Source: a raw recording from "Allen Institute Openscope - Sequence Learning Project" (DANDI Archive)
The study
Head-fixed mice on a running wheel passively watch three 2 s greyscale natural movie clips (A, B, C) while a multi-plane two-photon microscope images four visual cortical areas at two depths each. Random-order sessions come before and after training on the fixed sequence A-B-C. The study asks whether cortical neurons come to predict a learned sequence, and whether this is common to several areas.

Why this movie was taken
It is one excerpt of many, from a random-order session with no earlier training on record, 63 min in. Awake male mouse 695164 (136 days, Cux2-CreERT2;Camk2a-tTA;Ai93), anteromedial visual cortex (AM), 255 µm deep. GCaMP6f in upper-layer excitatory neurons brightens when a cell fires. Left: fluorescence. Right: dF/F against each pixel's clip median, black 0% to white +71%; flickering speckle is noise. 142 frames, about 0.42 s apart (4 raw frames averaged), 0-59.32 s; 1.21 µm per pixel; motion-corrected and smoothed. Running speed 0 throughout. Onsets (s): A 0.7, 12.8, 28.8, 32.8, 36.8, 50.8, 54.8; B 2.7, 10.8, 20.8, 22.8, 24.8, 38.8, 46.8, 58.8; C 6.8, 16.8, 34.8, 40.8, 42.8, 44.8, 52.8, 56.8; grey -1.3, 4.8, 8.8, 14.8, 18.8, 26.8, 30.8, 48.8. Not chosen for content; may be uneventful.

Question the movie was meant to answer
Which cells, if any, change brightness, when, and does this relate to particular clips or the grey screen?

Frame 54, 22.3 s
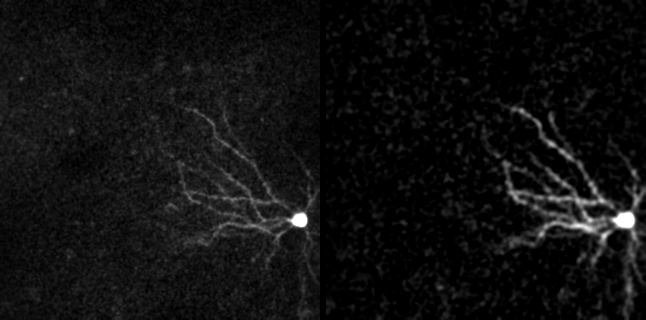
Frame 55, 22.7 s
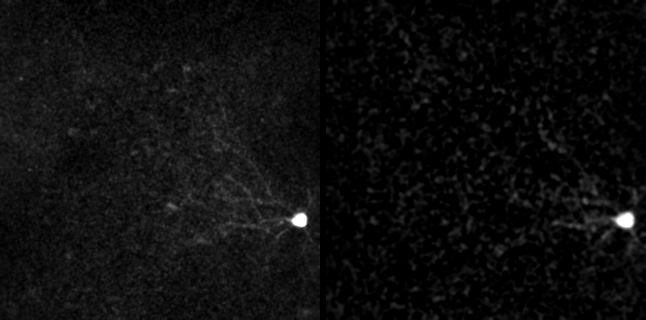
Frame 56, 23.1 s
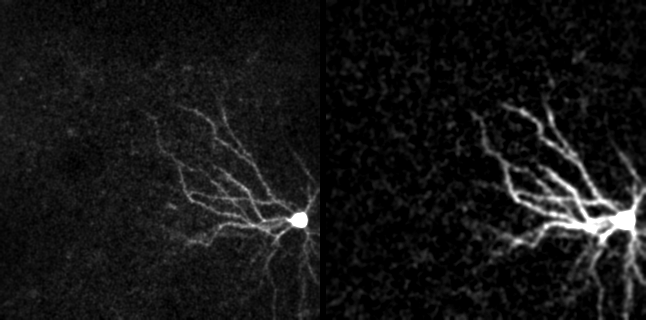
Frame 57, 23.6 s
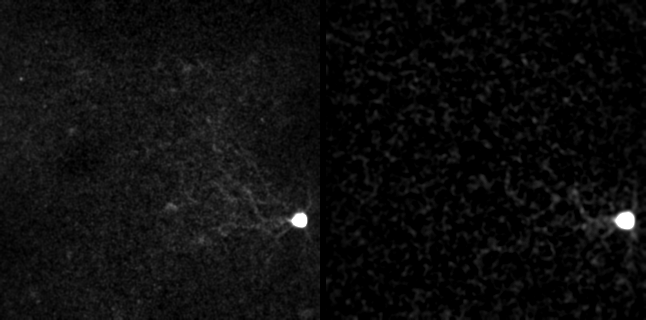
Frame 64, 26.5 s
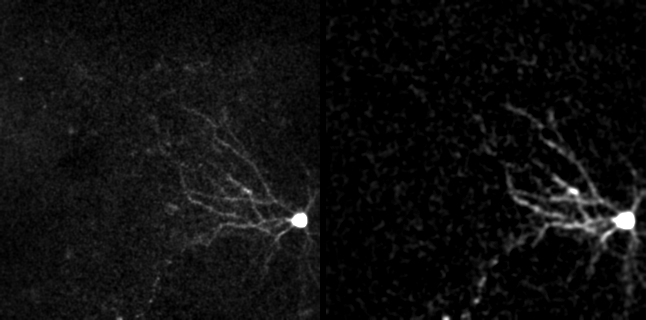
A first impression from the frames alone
Dendrites empty within a frame or two while the soma stays off scale for seconds. Seen: branches fade almost fully between 22.3 and 22.7 s, 23.1 and 23.6 s, and 26.5 and 26.9 s, each time beside a saturated soma. After 27.3 s the branches are nearly dark by 28.2 s, yet the soma stays clipped until about 30.3 s, drops quickly, shows a shoulder at 11-18% until 33.2 s and reaches baseline near 34.1 s. Known: thin branches have much membrane for their volume and clear calcium faster. Inference: a gap of seconds is large for GCaMP6f. It could reflect indicator saturation and buffering in the soma, slow somatic or nuclear calcium, store release, or continued firing that does not invade the dendrites well.

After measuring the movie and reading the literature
Dendrites dim faster than a bright cell body
In two unusually bright neurons, the thin branches lost their calcium glow within about a fifth to half of a second after each burst while the cell body took about one to two seconds, a difference already described in print, and one that the display's brightness ceiling made look like a plateau.

The cause cannot be tested here: there is no electrophysiology, nuclear marker or unaveraged recording. What is seen is a difference in decay. It appears in 5 of 6 bouts tried, in both cells where soma and dendrites could be measured together.

In the AM neuron, near, mid and far dendrites fall to about 12% one frame after the 23.1 s peak and to noise in the next. Their time constant, 0.2 s, is shorter than a frame; after 27.3 s it is 0.34-0.48 s. Masks drawn from the other bout agree. The soma takes about 1.2 and 1.9 s by unclipped pixels, or 0.8 and 1.3 s by a rim that never clips. The rim reverses the order in one of seven falling steps. A V1 neuron in another mouse has dendrites at 0.26-0.33 s and soma at 0.7-1.2 s in three bouts; a fourth could not be fitted.

The processing can have produced part of this. Clipping at 3833 units makes the 'off scale' plateau and the sudden drop; both vanish in unclipped pixels, and a synthetic test shows a plain exponential would look the same. If somatic signal is mainly nuclear, the somatic time constant is overestimated up to 1.8 fold. Four-frame averaging blurs dendritic decay, so dendrites may be faster than measured, but it acts equally on both compartments. Excerpting limits us to one minute. Lateral motion is at most 0.2 px, and neighbouring structures stay in focus while branches vanish.

Two measurements limit the explanation. First, ordinary cell bodies are also fast: 0.25 of the peak is left after one frame (median of 21 soma-sized events), and only 3 of 21 reach this soma's 0.63. Volume and membrane area alone are therefore insufficient; these two bright somata are unusually slow, which suggests heavy or nuclear indicator. Yet brightness did not predict decay in 71 other events. Second, first-bout kinetics underpredict the second bout. Clearance that slows with load, or late spikes that barely enter the dendrites, would both fit; in the V1 cell too the largest bout was slowest.

The basic difference is in print: PMC6974354 states that decay was slower in soma than dendrites in V1 and attributes decay differences to buffering, and PMC6664352 predicts it from volume. The dataset record does not mention it. What remains is a further example in two bright upper-layer cells, and a caution that clipped displays of such cells mimic sustained activity.

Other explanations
1. DISPLAY CLIPPING ALONE (about 0.04). It makes the plateau, but a never-clipped rim still decays in 0.77-1.34 s against 0.18-0.48 s in dendrites.
2. CONTINUED FIRING WITH POOR DENDRITIC INVASION (about 0.12 as the main cause). For: the second bout's soma stays above the level predicted from the first, with a hump at f72-f73. Against: dendrites are about 20 units or less at f72, 2-4 SD; after the first bout soma decline is smooth yet still slower than the dendrites; load-dependent decay gives the same excess, and in the V1 cell the largest bout was also the slowest (1.22 s against 0.69 and 1.09 s). Not excluded.
3. NUCLEAR OR OVERFILLED GCaMP (about 0.45 as a contributor, inside the best explanation). For: bright flat soma with no dark centre; ordinary cells faster. Against: nucleus unresolved; brightness does not predict decay.
4. STORE RELEASE (about 0.03). The f66-f67 rise (2374 to 2804) appears in the fit only; the fixed rim falls 762 to 618.
5. AXIAL MOTION (about 0.01). See checks.
6. INDICATOR SATURATION (about 0.05 as main cause). Might slow the larger bout; after f56 decline starts in the next frame.

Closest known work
NEAREST: PMC6974354 (opened, passages read): awake mouse V1, GCaMP6s, layer 5. Same: rise and decay slower in soma than in dendrites, decay differences attributed to buffering, citing Beaulieu-Laroche 2019 and Kerlin 2019. Differs: apical tree, slower indicator, nucleus-filled cells excluded. What is left as new: only another example, in upper-layer GCaMP6f cells with basal or oblique branches.
- PMC6664352 (opened, passages): dendritic calcium tau about 70 ms; somatic constant should be larger because of volume; GCaMP6f decay 142 ms.
- PMC8060029 (opened, passages): this genotype with cell-attached recording, somata only, fluorescence excluded from the nucleus.
- PMC4177405 (opened, passages): nuclear filling as a correlate of cytomorbidity; faster kinetics in transgenics, possibly from lower GCaMP and weaker buffering.
- PMC9699699 (opened, passages): nucleus-filled neurons show abnormal spontaneous calcium.
- PMC2262942 (opened, passages): GCaMP2 dendritic decay; no soma comparison seen.
- PMC9795003 (not opened; abstract opening): calcium develops faster in dendrites in culture.

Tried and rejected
- The earlier statement that hidden input is not needed rested on an in-sample fit (R2 0.961). That fit overshot the first bout (f59: 1294 against 938); trained on bout one it undershot bout two. The statement is withdrawn.
- First dendrite masks too wide or lacking background; rebuilt in a check.
- Rim at r 10-13 px too noisy. Blob ROI in checks misplaced, replaced by the spot at (248,192), a check.
- The 71-event comparison mixed somata, dendrites and spots; narrowed to 21 soma-sized events.
- Fourth V1 bout (f127) too weak for a dendrite fit.
- Frame-rate recovery impossible: only 4-frame averages.

